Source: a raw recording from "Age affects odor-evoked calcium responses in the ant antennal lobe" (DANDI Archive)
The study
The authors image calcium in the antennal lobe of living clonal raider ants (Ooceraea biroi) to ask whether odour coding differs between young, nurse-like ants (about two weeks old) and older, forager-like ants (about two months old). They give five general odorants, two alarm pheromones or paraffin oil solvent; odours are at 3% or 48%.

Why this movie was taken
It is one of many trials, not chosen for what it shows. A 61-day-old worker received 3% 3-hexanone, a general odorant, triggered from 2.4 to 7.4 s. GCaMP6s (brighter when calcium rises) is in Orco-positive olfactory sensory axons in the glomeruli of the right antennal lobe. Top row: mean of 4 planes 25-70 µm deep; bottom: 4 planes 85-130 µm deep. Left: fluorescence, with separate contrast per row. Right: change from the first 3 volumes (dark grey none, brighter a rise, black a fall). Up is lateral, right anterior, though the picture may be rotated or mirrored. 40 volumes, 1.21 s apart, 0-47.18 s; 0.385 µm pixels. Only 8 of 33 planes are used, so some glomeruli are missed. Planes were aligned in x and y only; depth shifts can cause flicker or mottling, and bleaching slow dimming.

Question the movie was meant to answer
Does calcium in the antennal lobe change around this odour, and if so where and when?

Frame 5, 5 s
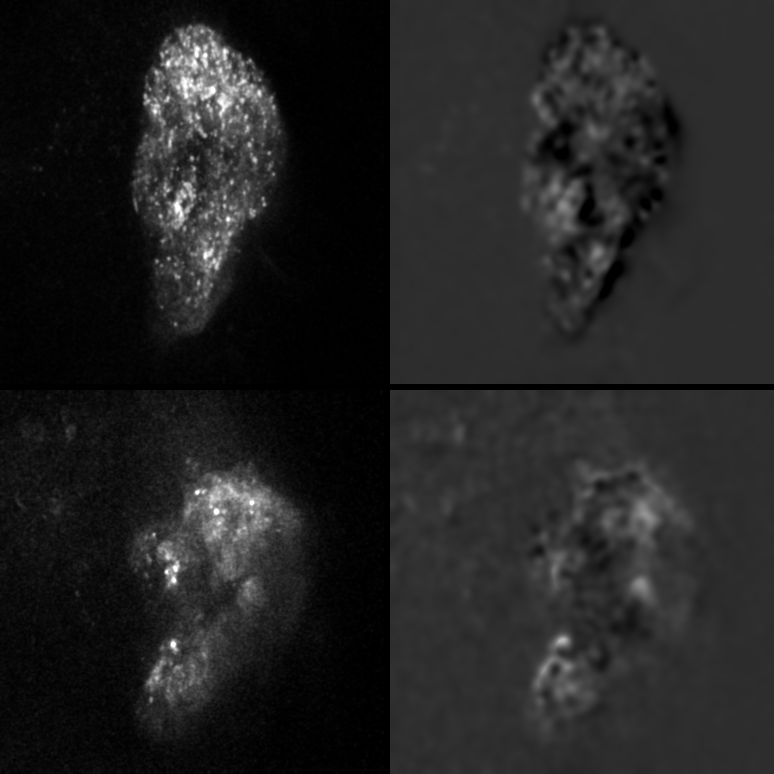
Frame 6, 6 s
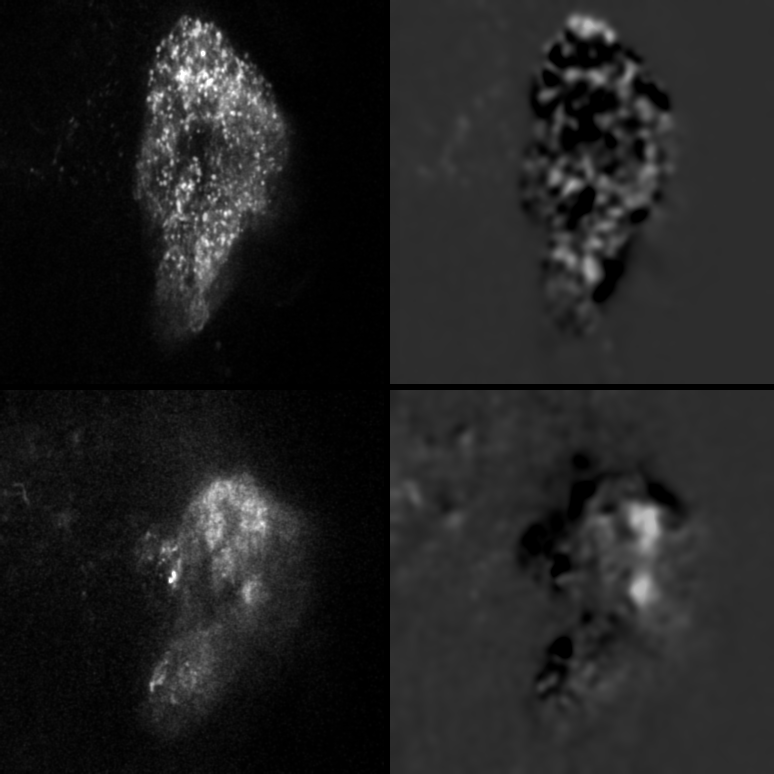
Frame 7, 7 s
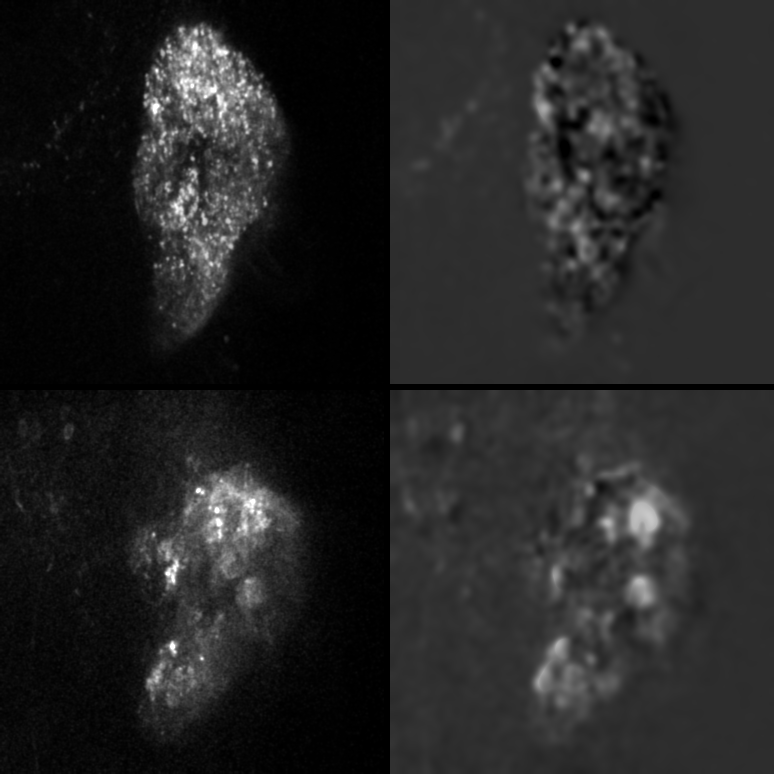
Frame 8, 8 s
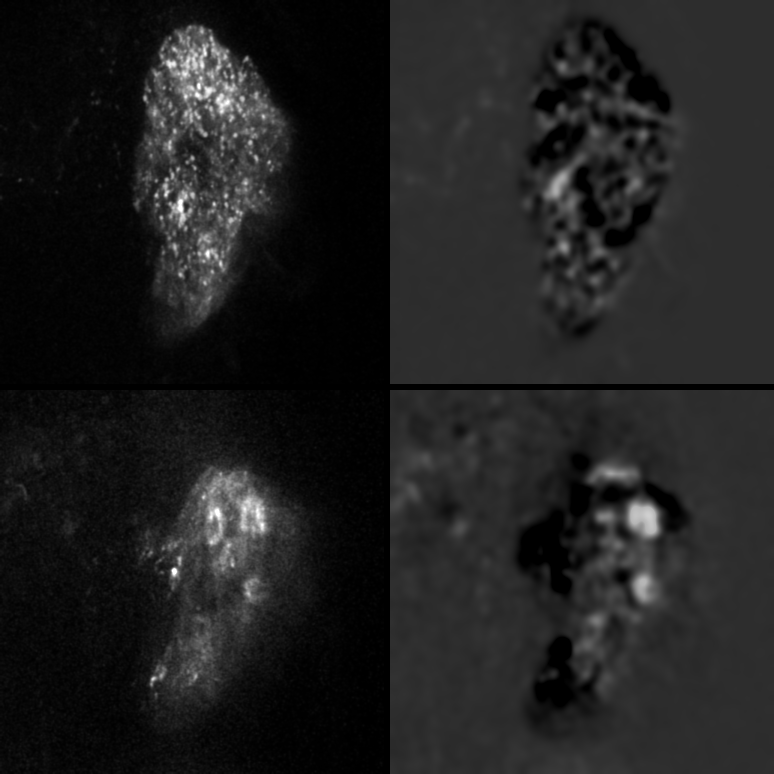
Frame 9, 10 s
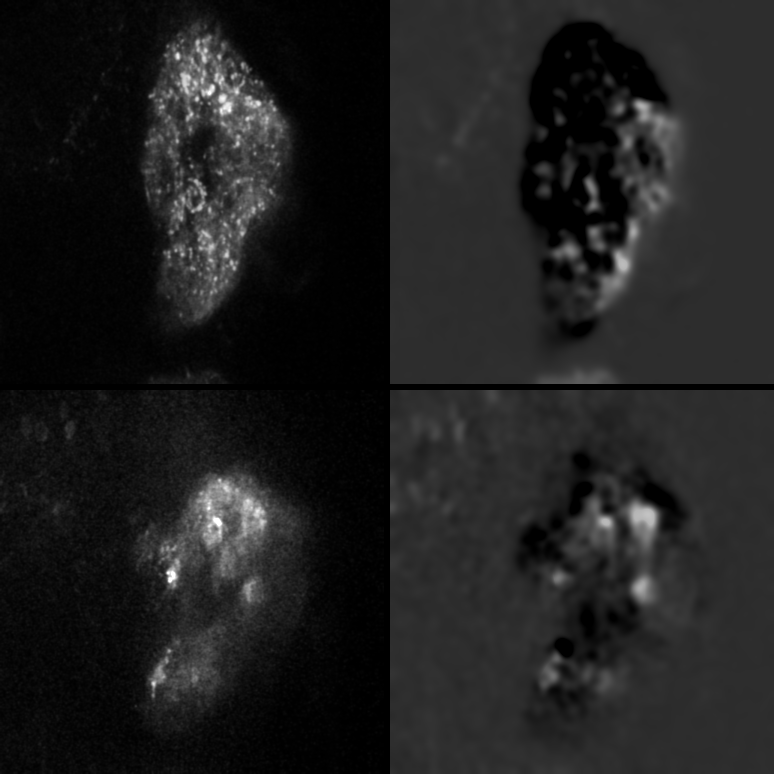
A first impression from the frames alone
Fibres outside the lobe gain calcium with the odour and clear before the anterolateral glomerulus. Seen: the fibres are almost invisible at rest, faint at 5 s, brightest at 7 s near the end of the pulse, still visible at 11-13 s, and close to rest by 18 s. The anterolateral glomerulus is still strongly raised then. The fibres stay visible in both brain positions (6, 7, 10 and 11 s), so a change of plane alone is unlikely. The background describes label only in Orco-positive axons in glomeruli. Inference: they could be stray sensory axons, or other neurons with leaky indicator expression that fire with odour, air flow or movement. The ant's brain movements also cluster in these seconds, so a motor or mechanosensory neuron is a real alternative. The earlier summary says the same fibres rose in another 3% 3-hexanone trial of this ant but not with 4-methyl-3-heptanone, which argues against a pure air-pulse or movement signal.

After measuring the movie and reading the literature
Fibres outside the smell centre brighten with odour
In one ant, in two of two recordings with the odour 3-hexanone, faint beaded fibres outside the brain's first smell centre brightened within seconds and faded sooner than the responding part of that centre, though the calcium dye is described as being only in smell-sensing cells; what the fibres are is unknown.

What is missing comes first. No solvent trial or full stack could be opened, and the test meant to remove focus effects, bead energy in depth-matched frames, did not separate odour from control: 3 of 5 frames higher in the main movie, and 3 of 5 in the trial with another odour.

The brightening itself is there. In the main movie a diagonal row of beads behind the lobe appears at 4.8 s, is strong at 6-11 s and is nearly gone by 18-21 s. The brain jumps in depth in these seconds, and averaging four planes 15 µm apart lets thin fibres come and go, so this movie alone would not suffice.

The better evidence is the other 3-hexanone trial of the same ant, which was almost still. The same row rose from 19-29 to 132 units above its surroundings and decayed smoothly (size inflated by picking the mask there). Beads picked from late frames instead also rose. The same fibre row is thus seen in 2 of 2 3-hexanone trials of one ant.

A trimmed mean of the field around the fibres rose in 4 of 4 3% 3-hexanone trials from three ants (+36, +35, +24, +16%), in 0 of 1 trial with 4-methyl-3-heptanone despite the same valves and a large movement, and unclearly in 1 of 1 trial at 48%. A lower field also rose by 7-21%, so part of the diffuse signal may be glow. In one other ant, a fibre appeared as another faded, as a depth shift would give.

The field fell to half before the strongest glomerulus in 4 of 4 trials (frames 9-10 against 14-32). Slow dimming exaggerates this, and the onset order is unresolved.

Cell type is untested. Fibres and bodies outside the lobe are visible in several ants, an earlier Orco-promoter ant line leaks in larvae, and a mosquito orco line has ectopic brain expression. I prefer off-target central neurons, at about 55%; stray sensory axons remain possible. The deep bodies gave no usable response.

The nearest opened paper, the source, measures glomeruli only. Odour activity beyond the lobe is known in honey bees. What is left as new is such a signal in this ant and line; the Cell 2023 paper on the line could not be opened. Tracing through all 33 planes and the solvent trials would decide it.

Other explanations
1. Stray Orco-positive sensory axons (about 20%): fits odour preference and the stated label. A faster fall than the strongest glomerulus does not exclude them, as sensory types differ in kinetics and bright signals may decay more slowly.
2. Depth shift (about 12%): the main movie and rec_16043635 move in these seconds; beads seen at rest differ from those seen with odour even in rec_16037761. Against: rec_16037761 nearly still with a smooth decay; trimmed field also rises; the large movement at frames 8-10 of the 4-methyl-3-heptanone trial (texture correlation 0.42) gave no rise.
3. Movement, arousal or air-flow neurons (about 10%): one trial with the same valves and a movement is negative; an arousal caused specifically by 3-hexanone is not excluded.
4. Scatter or glow from responding deep glomeruli (about 3% for the fibres; an unknown part of the diffuse rise): the lower field rose 7-21% in all 3-hexanone trials. Cannot make sharp beads; decays sooner than the strongest glomerulus.
5. Bleaching or display scaling: cannot give a rise and return at fixed contrast.

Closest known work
Nearest opened: PMC11265976, same data and odour, glomeruli only. Left as new: an odour-linked signal outside the lobe in this line.
PMC13692247 (opened): off-target or leaky GCaMP6s in an earlier Orco-promoter line, clonal raider ant larvae; same kind of leak, but head sensory cells, no adult brain fibres.
PMC6042464 (opened in passages): ectopic brain expression in an Aedes orco-GAL4 line; no activity.
PMC9917304 (opened in passages): honey bee pan-neuronal GCaMP6f responds to odours in lateral horn and mushroom body; such activity is known in a related insect.
PMC5063964 (abstract only): mosquito Orco axons also reach the suboesophageal zone.
PMC13733831 (abstract only).
PMC10334690, Hart et al. 2023, Cell, which describes the line: not in the open collection; may report label outside the lobe. Unchecked.

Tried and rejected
Top-pixel bead score: rises in main, rec_16037761, rec_16043635, but depth-sensitive. Beads picked in the stimulus window: biased by selection. Beads picked at rest: rose modestly in rec_16037761 (80-84 to 98), rec_16034197 (109-123 to 141) and rec_16043635 (100-126 to 148), erratic in main (20-51 to 28-57), fell in the 4-methyl-3-heptanone trial (64 to 38) and the 48% trial. Depth-matched energy: not discriminating, counts above. Fibre mask moved from rec_16037761 to main: no consistent rise (frame 7 +11.5, frame 8 -11.5), probably failed registration; its wider ring did rise, 31 to 57. Deep bodies: follow depth jumps. Anterior control field flat, but only about 3 units, near the display floor, so a weak control.
COULD PROCESSING MAKE IT? Each panel averages 4 planes 15 µm apart after x-y alignment only, so thin fibres can enter or leave a sampled plane; this could produce bead changes and part of the main movie's picture. It does not readily explain the still trial. The field lies at few grey levels of an 8-bit display, so percentages are approximate.

